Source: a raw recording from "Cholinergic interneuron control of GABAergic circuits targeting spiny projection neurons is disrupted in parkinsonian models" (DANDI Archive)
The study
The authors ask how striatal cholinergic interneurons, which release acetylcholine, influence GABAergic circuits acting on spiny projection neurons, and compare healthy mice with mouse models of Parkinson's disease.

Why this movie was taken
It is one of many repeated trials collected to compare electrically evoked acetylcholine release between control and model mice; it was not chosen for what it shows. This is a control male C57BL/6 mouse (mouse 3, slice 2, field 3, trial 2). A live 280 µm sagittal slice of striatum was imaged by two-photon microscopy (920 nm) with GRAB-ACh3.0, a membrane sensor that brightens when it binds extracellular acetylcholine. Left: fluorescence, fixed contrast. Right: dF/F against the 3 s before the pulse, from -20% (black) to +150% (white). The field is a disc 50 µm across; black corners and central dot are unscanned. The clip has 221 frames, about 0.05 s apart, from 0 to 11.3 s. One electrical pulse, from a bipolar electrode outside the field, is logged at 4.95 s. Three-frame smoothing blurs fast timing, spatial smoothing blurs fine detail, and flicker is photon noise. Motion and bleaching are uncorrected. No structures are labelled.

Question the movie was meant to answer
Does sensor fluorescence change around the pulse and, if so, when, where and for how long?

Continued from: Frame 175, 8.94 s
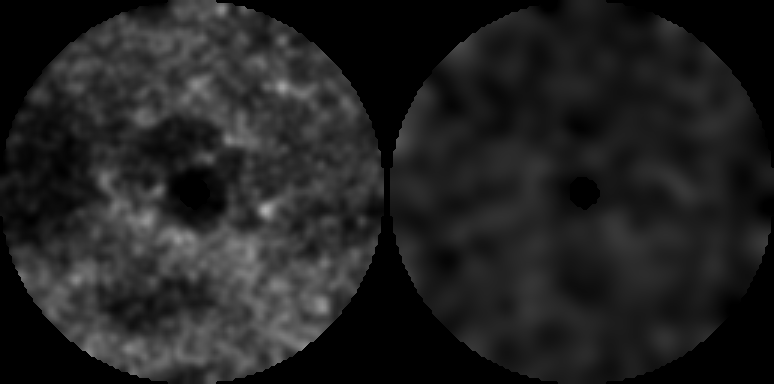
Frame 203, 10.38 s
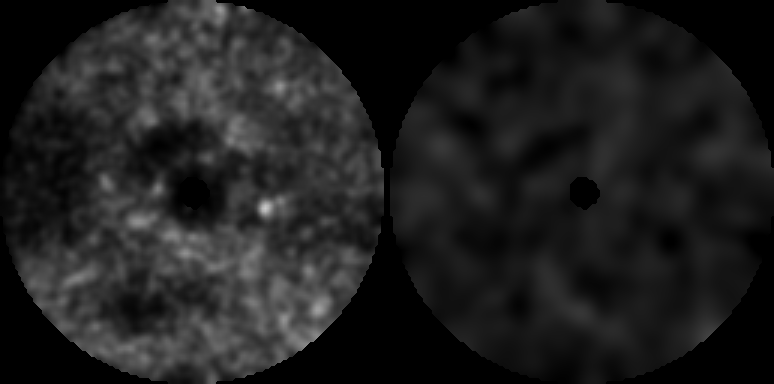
The striatum stays at rest from about 4 to 5.4 s after the pulse, with no field-wide acetylcholine release and no recovery step that would reveal an earlier hidden pause. GRAB-ACh3.0 now averages about 2% below the reference in inner and outer neuropil. Because it has come down gradually, at about the rate seen before the pulse, bleaching explains the deficit better than less tonic acetylcholine, although this one trial cannot exclude a small contribution.

A small pale patch in the neuropil between the central and smaller dim areas at 10.12 s was not there at 9.91 s and has changed shape by 10.38 s. The dark streak over the central dim area at 10.38 s lies where low baseline magnifies noise. Neither outlasts the flicker, so neither marks local release or loss. In this trial the healthy tissue's evoked signal was thus a single transient, largely over within about a second, probably because acetylcholinesterase cleared the transmitter and kept it from building up again.

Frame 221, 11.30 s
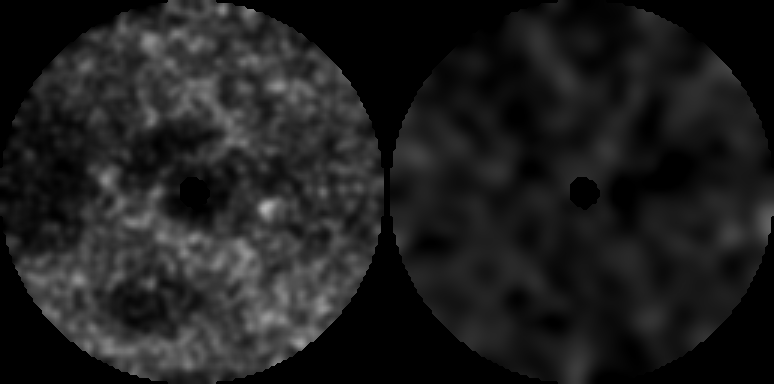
The striatum stays at rest to the end of the recording, about 6.3 s after the pulse, with no renewed acetylcholine release across the field. GRAB-ACh3.0 ends about 3% below the reference, continuing a slow, shared decline that was already present before the pulse. Bleaching is therefore the simplest explanation, and a small fall in tonic acetylcholine is not needed, though it is not excluded.

The dark patch between the centre and the bright spot's side of the field at 11.30 s was absent at 11.15 s, and the pale rim patch seen with it was weak or missing just before. The last smoothed frame may average fewer raw frames, making noise coarser, so neither is evidence of local loss or release.

In this trial, then, one pulse raised acetylcholine through nearly all the responsive neuropil within about 0.1 s, and the signal largely faded within about a second. Rapid breakdown by acetylcholinesterase probably explains that brevity, but the enzyme was not tested here, and sensor unbinding sets a limit on how fast the fall could look.

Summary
Cholinergic axons branch densely through striatal neuropil, where GRAB-ACh3.0 reports the balance between acetylcholine release and clearance. From 0 to 4.83 s the tissue showed no field-wide transient, only a slow decline of about 1% per second that fits bleaching; steady tonic acetylcholine could be hidden in the baseline. The sensor began to brighten at 4.88 s, slightly before the logged pulse, probably because smoothing mixes in the next scan, during which the pulse fell. By 4.98–5.03 s the neuropil averaged about 80% dF/F, as expected if the pulse drove many axons to release together. The inner field led both the rise and the fall; other slices show the same order at the same frames, so scan phase explains it best. The signal lost about 40% of its height by 5.14 s, was near 20% in the outer field by 5.34 s, about 6% by 5.60 s and within a few percent of the reference by 6.06 s, a decay with a time constant of about 0.2 s. Acetylcholinesterase probably drove this clearance, with diffusion and sensor unbinding also shaping the visible fall. No second field-wide release of that kind followed through 11.30 s.

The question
Yes, and clearly for this trial: sensor fluorescence rises once, around the pulse. The rise is first visible at 4.88 s, peaks at 4.98–5.03 s and is largely over by 5.60 s, with the field close to the reference by 6.06 s. It covers nearly all the sensor-bearing neuropil, while much of the dim areas' interior and one bright spot respond weakly; the 5.03 s frame shows this pattern well. Frames from 0 to 4.83 s and from 6.06 to 11.30 s show no comparable event. The exact onset, any local release sites, a last few percent of residual signal and small late changes are only partly answered, because of smoothing, noise, bleaching and a shift of about 0.3 µm at the pulse. One control trial cannot address the comparison with Parkinson's models.

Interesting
1. Acetylcholine rose across nearly all the neuropil, without a clear hotspot. This could mean that many overlapping release sites produce a shared signal; modelling and other sensor work suggest that each site acts over only a few micrometres or less (PMC8878708), which smoothing here would hide. I am moderately sure of the breadth, less so of its cause. Averaging aligned trials without spatial smoothing, and using weaker stimulation, could reveal discrete sites.

2. A bright spot beside the centre barely responded, while a different, farther-out bright spot brightened with the tissue and faded more slowly, still near 25% at 5.60 s when its neighbours were below 10%. The first may be autofluorescent material or intracellular sensor. I am fairly sure it responded weakly, unsure why. The second may mark slower local clearance, but noise or tissue shift could mimic it, so my confidence there is low. Repeat trials with motion correction, saturating acetylcholine and spectral imaging of unlabelled tissue would help.

3. No clear dip followed the response, and fluorescence ended about 3% below the reference. Because the same slow decline preceded the pulse, and occurs in other slices, bleaching probably explains it. A cholinergic pause too small to see remains possible. No-pulse trials, a muscarinic antagonist to set the sensor's unbound level, and simultaneous interneuron recordings would separate these.

